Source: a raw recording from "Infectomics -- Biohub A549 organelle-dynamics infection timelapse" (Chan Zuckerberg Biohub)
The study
Live human A549 lung adenocarcinoma cells with fluorescent reporters are filmed over time on Mantis, a combined label-free and light-sheet microscope. With this marker there are three conditions of 81 fields each: uninfected control (well B2), dengue virus at MOI 5 (B3) and Zika virus at MOI 5 (B4). Fields of one well can overlap, so they are not independent replicates.

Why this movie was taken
It is one field from the dengue well, part of a systematic collection on organelle dynamics during infection. It was not chosen for what it shows and may be uneventful. Left panel: fluorescence, green = CAAX-mScarlet (plasma membrane), magenta = H2B-IFP (nucleus). Right panel: label-free phase of the same field, one plane only. No channel reports which cells are infected. There are 11 frames, 120 min apart, from 5 h to 25 h after infection (taking the archive's 'hours post perturbation' as the first frame); 0.260 µm per pixel. Fluorescence is a projection that may miss part of the cells' depth, shown at gamma 0.7 with fixed contrast; bright parts can saturate. Bleaching, drift and focus are not corrected.

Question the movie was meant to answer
What, if anything, changes in the cells' shape, membrane, nuclei, phase appearance and number over this period in the dengue-exposed well, and does it differ from the uninfected and Zika wells?

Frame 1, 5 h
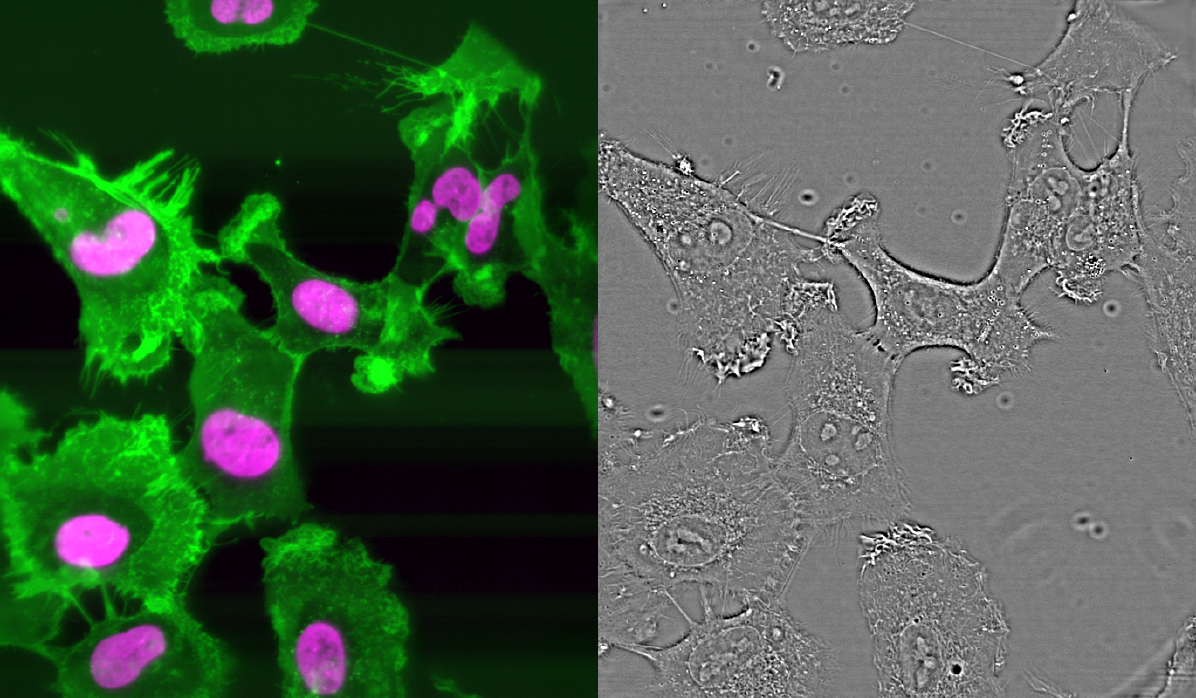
These A549 cells are flat, motile epithelial tumour cells on an open substrate, and at 5 h they look alive, well spread and in interphase. CAAX-mScarlet is held by its lipid tail in the inner leaflet of the plasma membrane, so it shines brightest where membrane folds or stacks. It marks ruffles at several cell margins, matched by crinkled edges in phase, along with fine spikes that are filopodia or retraction fibres. Thin strands still link neighbours, and the dimmer puncta inside cells are probably endosomes or other internal membrane. Such ruffling normally reflects actin pushing the edge forward.

H2B-IFP reports chromatin: most nuclei are smooth ovals, with nucleoli clear in phase, and none shows condensed mitotic chromosomes. Some are irregular. One kidney-shaped nucleus has a small, faint H2B body nearby, probably a micronucleus, and the upper-right group holds lobed nuclei plus a small separate one. Aneuploid tumour lines often show this, and it is present too early to credit to virus.

In other work, dengue enters by endocytosis and replicates on remodelled ER, which neither marker labels. The experiment therefore asks whether infection eventually alters shape, adhesion, division or survival. Nothing here identifies an infected cell.

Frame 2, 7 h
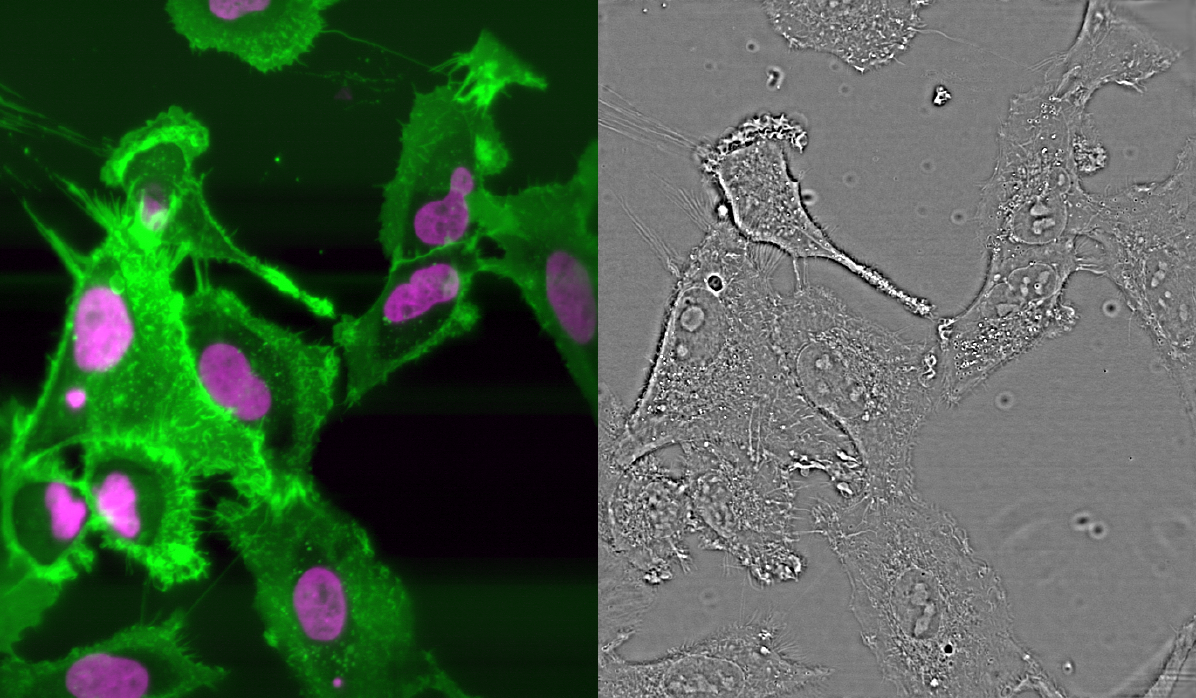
The cells have crawled and rearranged without visible loss of health. The small cell in the middle has probably travelled up and left past its neighbour. Its crescent-shaped ruffle now leads, and a narrow tail points back to where it was, the form of a polarised migrating cell. In other cells, Rac-driven actin pushes such a front while myosin pulls in the rear. Its nucleus looks dim and cut off, perhaps because it lies partly outside the projected depth.

The cell with the kidney-shaped nucleus has moved down, leaving retraction fibres still stuck to the substrate behind it. Its nucleus is now oval, and the H2B body, probably the same micronucleus, lies on the other side.

At lower left, two small, bright nuclei lie side by side where one cell had been. They are probably daughters of a division completed between frames, though a neighbour moving in is possible. The upper-right group now reads as two cells with lobed nuclei.

Nothing here points to dengue damage.

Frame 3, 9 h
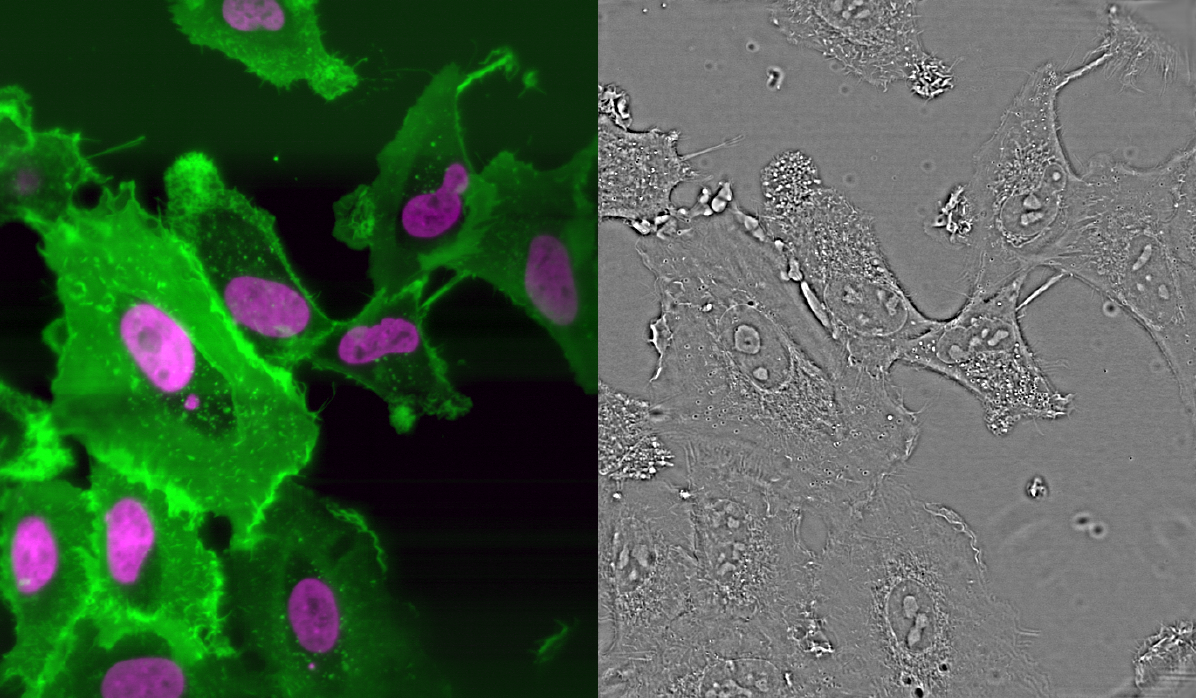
The likely division at lower left has run on into G1. The two small, intensely labelled nuclei have grown into larger, smoother and dimmer ovals with clear nucleoli, and their cells have flattened. That is expected as chromatin decondenses and the nuclei import protein, and it makes two daughters more convincing than a neighbour moving in.

The cell with the probable micronucleus has spread into a broad sheet, its folded surface replaced by smoother membrane, and the small H2B body still sits by its nucleus. CAAX puncta cluster beside that nucleus, probably endosomal or Golgi-derived carriers. The lower-centre cell also has a small H2B body at both times, so micronuclei are not unique to one cell.

Above, a neighbour has elongated into the space left by the small migrating cell, which is probably the faint-nucleus cell now at far left. The two lobed-nucleus cells have pulled apart.

Spreading, migration and apparent division show active cells, but cannot reveal whether dengue is replicating.

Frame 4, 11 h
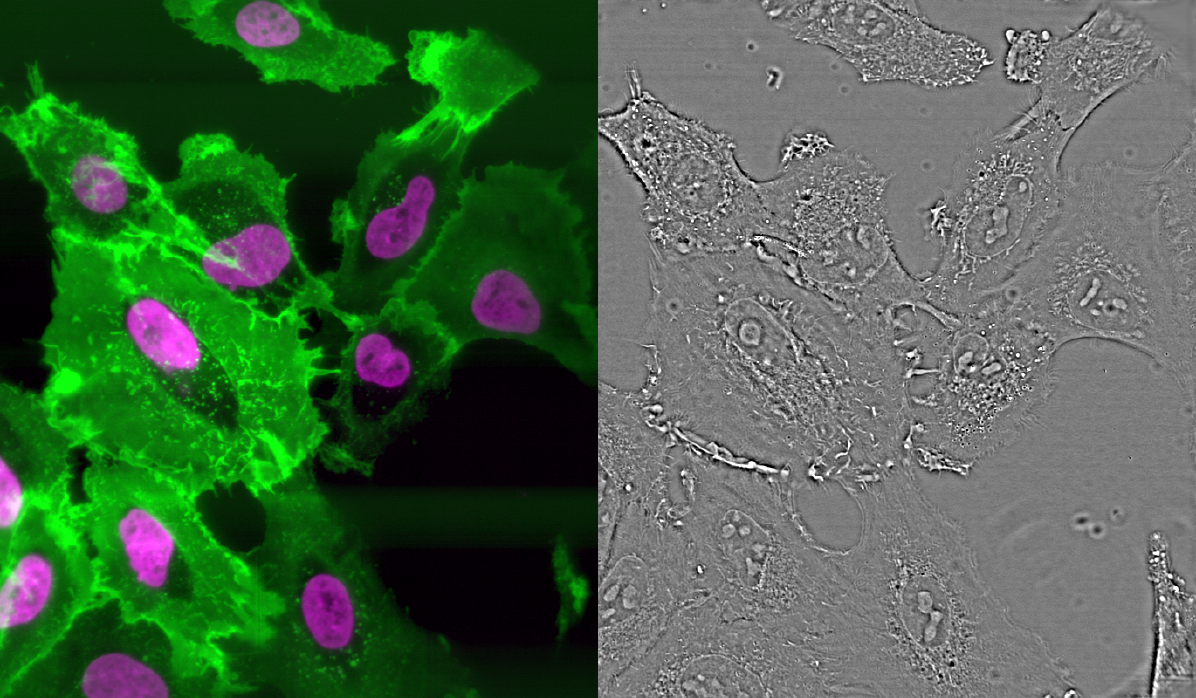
The cells are packing together and reworking their contacts, still without visible damage. The faint-nucleus cell at far left has moved in against its neighbours, and its nucleus is now clearly visible, supporting the earlier idea that it lay partly outside the projected depth. CAAX-rich folds from this contact cross the elongated neighbour's nucleus, which now looks notched, so one cell's edge probably overlaps the other.

The broad sheet cell has gained short, curved CAAX ridges, probably ruffles or microvilli on its surface, and a spiky margin facing the small lobed-nucleus cell. That cell's nucleus has become more compact, probably as tension on it changed.

The sheet cell's H2B body is now only a faint smear, and the lower-centre one is not visible. Both could have left the imaged depth; rupture or rejoining the nucleus cannot be excluded.

At upper right, a thin protrusion has become a broad, ruffled lamella, possibly a new leading edge or another cell arriving. Such activity does not distinguish infected from uninfected cells.

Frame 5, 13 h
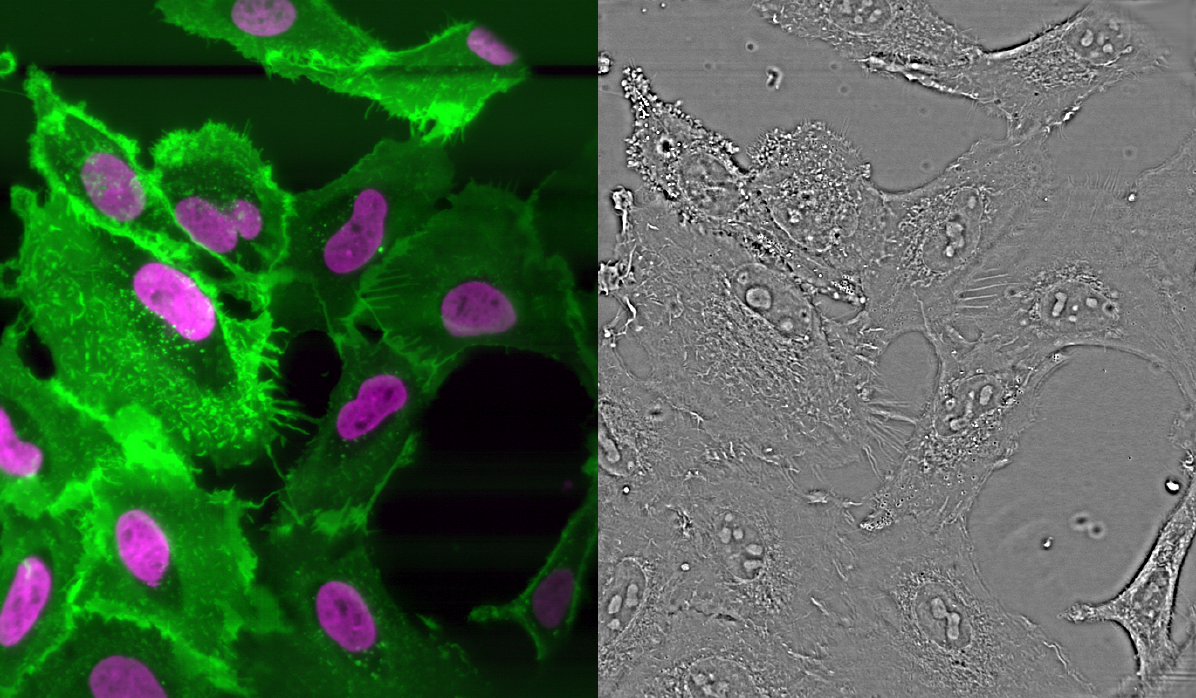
The cells are trading contacts and reshaping rather than dying. The sheet cell has drawn its lower-right margin back, leaving straight retraction fibres still anchored beyond it, and short curved CAAX ridges now cover much of its surface. These are probably microvilli or small folds, perhaps storing membrane as the spread area shrinks.

The elongated neighbour has become more compact, and its nucleus is now two unequal lobes joined by a narrow neck. The CAAX-rich border lies alongside it rather than across it, so the notch at 11 h was probably real deformation, not just overlap. Smooth chromatin argues against mitosis or apoptotic fragmentation.

The upper-right lamella now shows its own nucleus, so it belonged to an arriving cell. The lobed-nucleus cell it left has flattened and lost its ruffles. Another spindly cell has entered at lower right.

The far-left cell and its compact neighbour look grainier in phase, probably because they are thicker; stress is possible, but infection remains unreadable.

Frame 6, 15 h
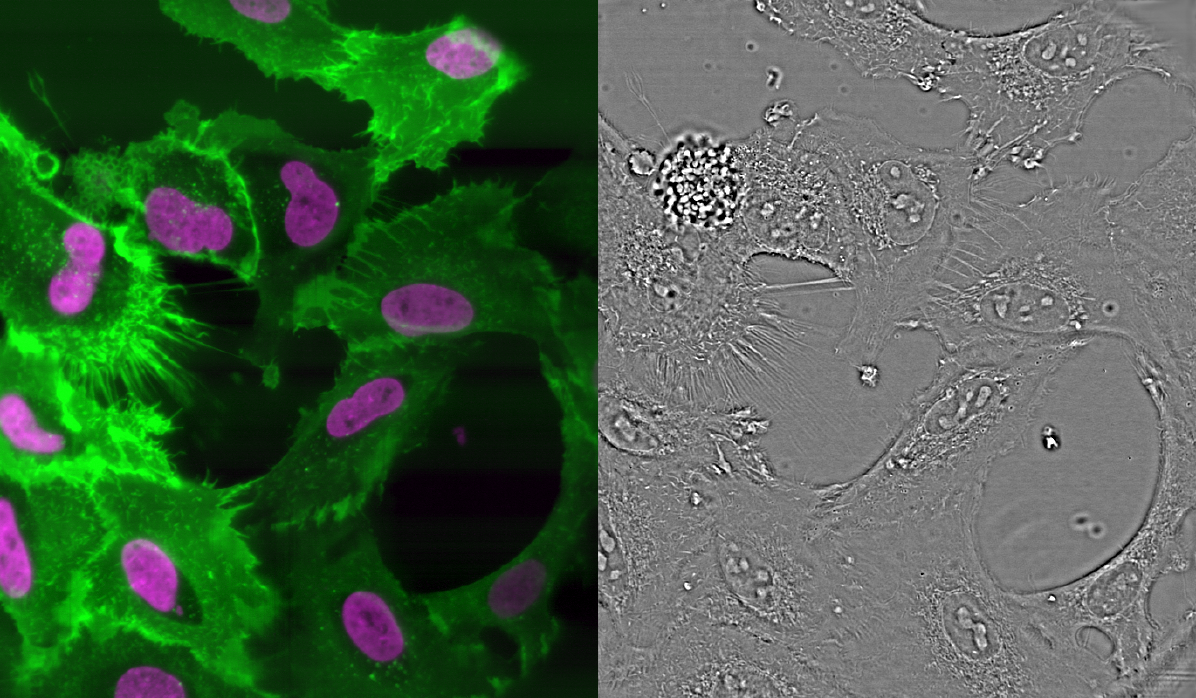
The first likely death has occurred: the far-left cell has collapsed into a rounded mass of blebs, coarse and refractile in phase, where its nucleus lay at 13 h. CAAX outlines many small rings plus one larger vesicle, as expected when cortical contraction pushes membrane outward in apoptosis. Thin fibres remain where its upper tip was anchored. Only a faint H2B trace is left in the mass; the nucleus may have lifted out of the projected depth or lost its chromatin signal, so fragmentation cannot be confirmed.

The graininess at 13 h was therefore probably early distress in this cell, not just thickness, but its similarly grainy compact neighbour has survived and flattened, with its nuclear lobes now more broadly joined.

The sheet cell has pulled left, leaving a fan of retraction fibres, and its nucleus is pinched at the waist, probably by mechanical strain. One daughter of the earlier division now has a small H2B body beside its nucleus, possibly chromatin mis-segregated in that mitosis. At lower right, the spindly cell has spread along the gap.

One death cannot be assigned to dengue without the control wells.

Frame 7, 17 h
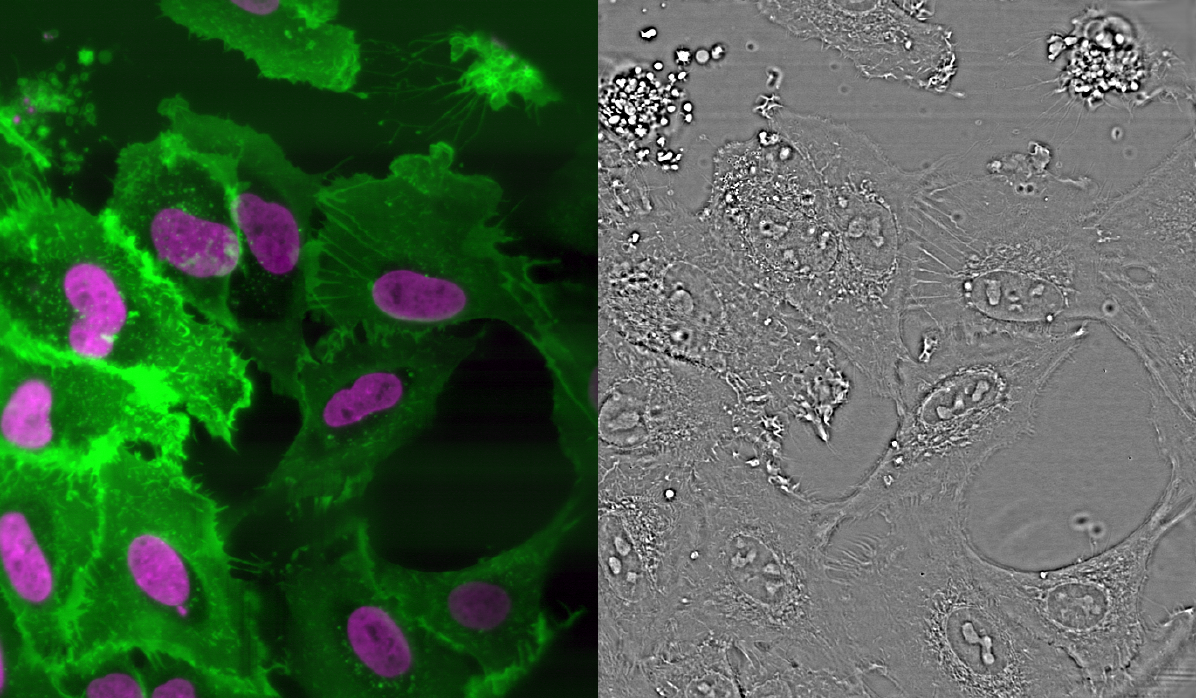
A second cell has probably died. The upper-right cell, spread and attached at 15 h, has collapsed into a small blebbed mass, coarse and refractile in phase, leaving long branching CAAX fibres where it had been anchored. The heavy blebbing favours apoptosis over mitotic rounding. H2B cannot settle this, because the rounded, nucleus-like part of the mass lies just beyond the fluorescence field, which cuts off this corner.

The first dead cell's mass, still about 22 µm across, has shifted by roughly 25 µm and shed separate CAAX-ringed vesicles. A few small H2B specks lie in it, which makes nuclear fragmentation, and so apoptosis, more convincing than at 15 h.

The survivors remain active. The sheet cell has reversed its retraction, advancing a ruffled edge over the ground its fibres had spanned, and its compact neighbour has drawn close to the next cell, narrowing their gap. That neighbour is again coarsely granular around the nucleus, possibly stress. At the bottom edge, two nuclei replace one, perhaps a division or an arrival.

Two deaths in four hours are suggestive, but dengue, stress and imaging damage cannot be separated here.

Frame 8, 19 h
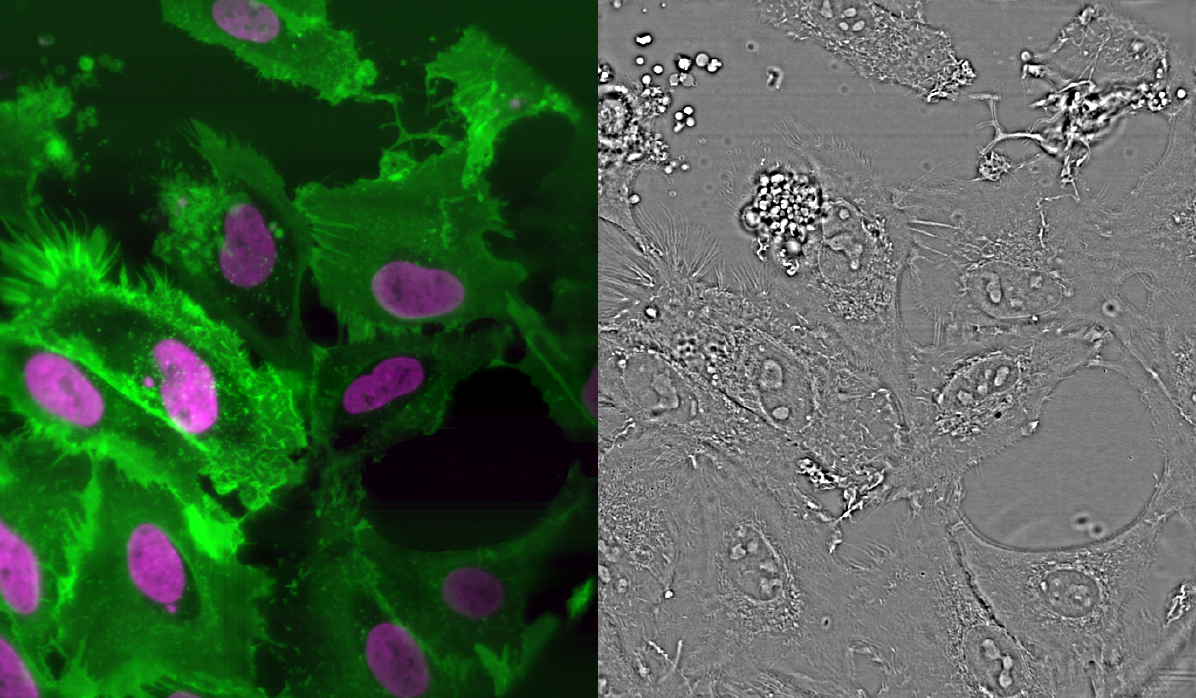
A third cell has probably died: the compact neighbour with the notched nucleus has collapsed into a refractile, blebbed mass about 20 µm across, with only faint H2B traces. It was coarsely granular at 13 and 17 h, like the first cell before its collapse, so that texture may be an early sign of distress here. The adjoining cell remains attached, with an intact nucleus.

At upper right, the blebbed mass has opened into a refractile tangle with branched processes, lying across a flat CAAX-bearing sheet. Because the tangle and the sheet are distinct, a neighbour has probably crept beneath the dead cell's remains; respreading of the same cell is less likely. The remains hold only a small H2B speck, and the sheet's own nucleus could lie beyond the cut-off corner of the fluorescence.

The sheet cell near the left has advanced into the gap, trailing retraction fibres, and its nucleus has travelled with it and lost its waist, which fits reversible strain. Its H2B body is visible again, favouring a move out of the imaged depth over rupture at 11 h.

The deaths still cannot be assigned to dengue without the control wells.

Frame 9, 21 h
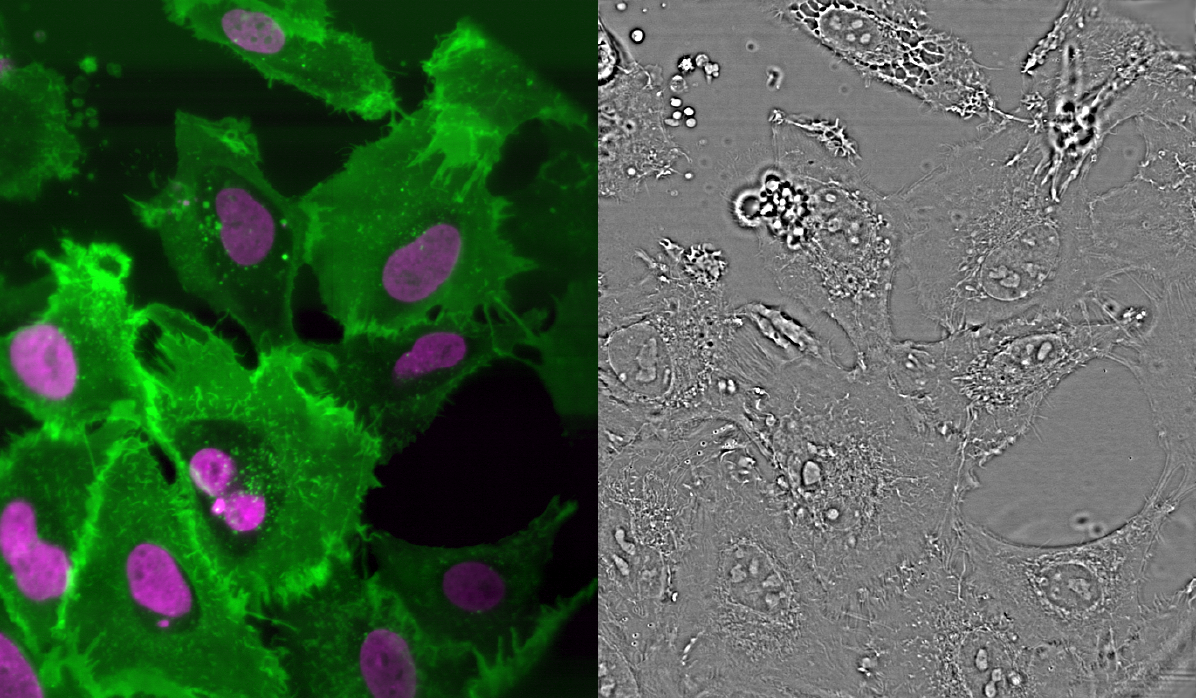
The sheet cell's chromatin has been squeezed into two rounded bodies, with its micronucleus still between them. Mitosis with failed cytokinesis could also leave two bodies, but one large and one small nucleolus, like those in its nucleus at 19 h, now sit one in each lobe. Nucleoli normally disperse in mitosis, so their persistence favours a nucleus pinched as the cell spread into the gap, perhaps with a thin neck still joining the lobes. The cell stays broad and ruffled, so apoptotic fragmentation is unlikely. A nucleus at the left edge now looks notched too.

The compact neighbour's death holds: its refractile mass has shrunk and lost most CAAX signal, while the adjoining cell has advanced a lamella around it. At upper right, refractile remains still lie over a broad sheet that now meets the neighbouring cell, which again fits a neighbour crawling beneath them rather than recovery. That sheet's nucleus may lie beyond the fluorescence edge.

The top cell has abruptly become foamy in phase around an intact nucleus, probably from vacuoles. CAAX does not outline them, so swollen internal compartments are possible, but neither their origin nor a dengue link can be read here.

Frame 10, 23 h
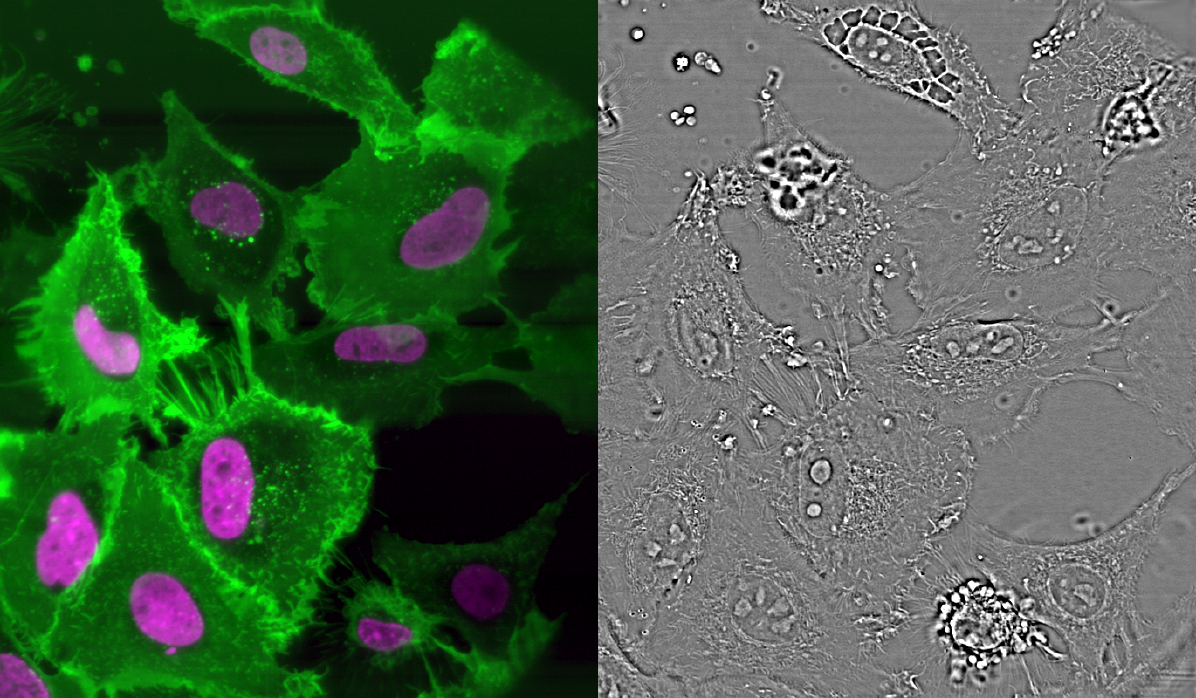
The sheet cell's two chromatin lobes are again one smooth oval nucleus, which strongly favours reversible squeezing over mitosis at 21 h. The strain may have eased as the cell drew back its upper margin, leaving taut retraction fibres across the ground it had covered. Its micronucleus is at most a faint smear. The neighbour to its upper left has become narrow and spiky, and its nucleus has bent into a kidney shape, so these nuclei deform readily as cells pull and crawl.

At the bottom, a spread cell has contracted abruptly into a blebbed, refractile body with radiating fibres. Its nucleus is smaller and angular but unfragmented, without a mitotic plate, so this is probably early death; recovery remains possible.

The top cell's foam has become fewer, larger compartments around its nucleus, probably by vacuole fusion or swelling. It stays attached, so vacuolation has not yet led to collapse. Neither change can be tied to dengue without the control wells.

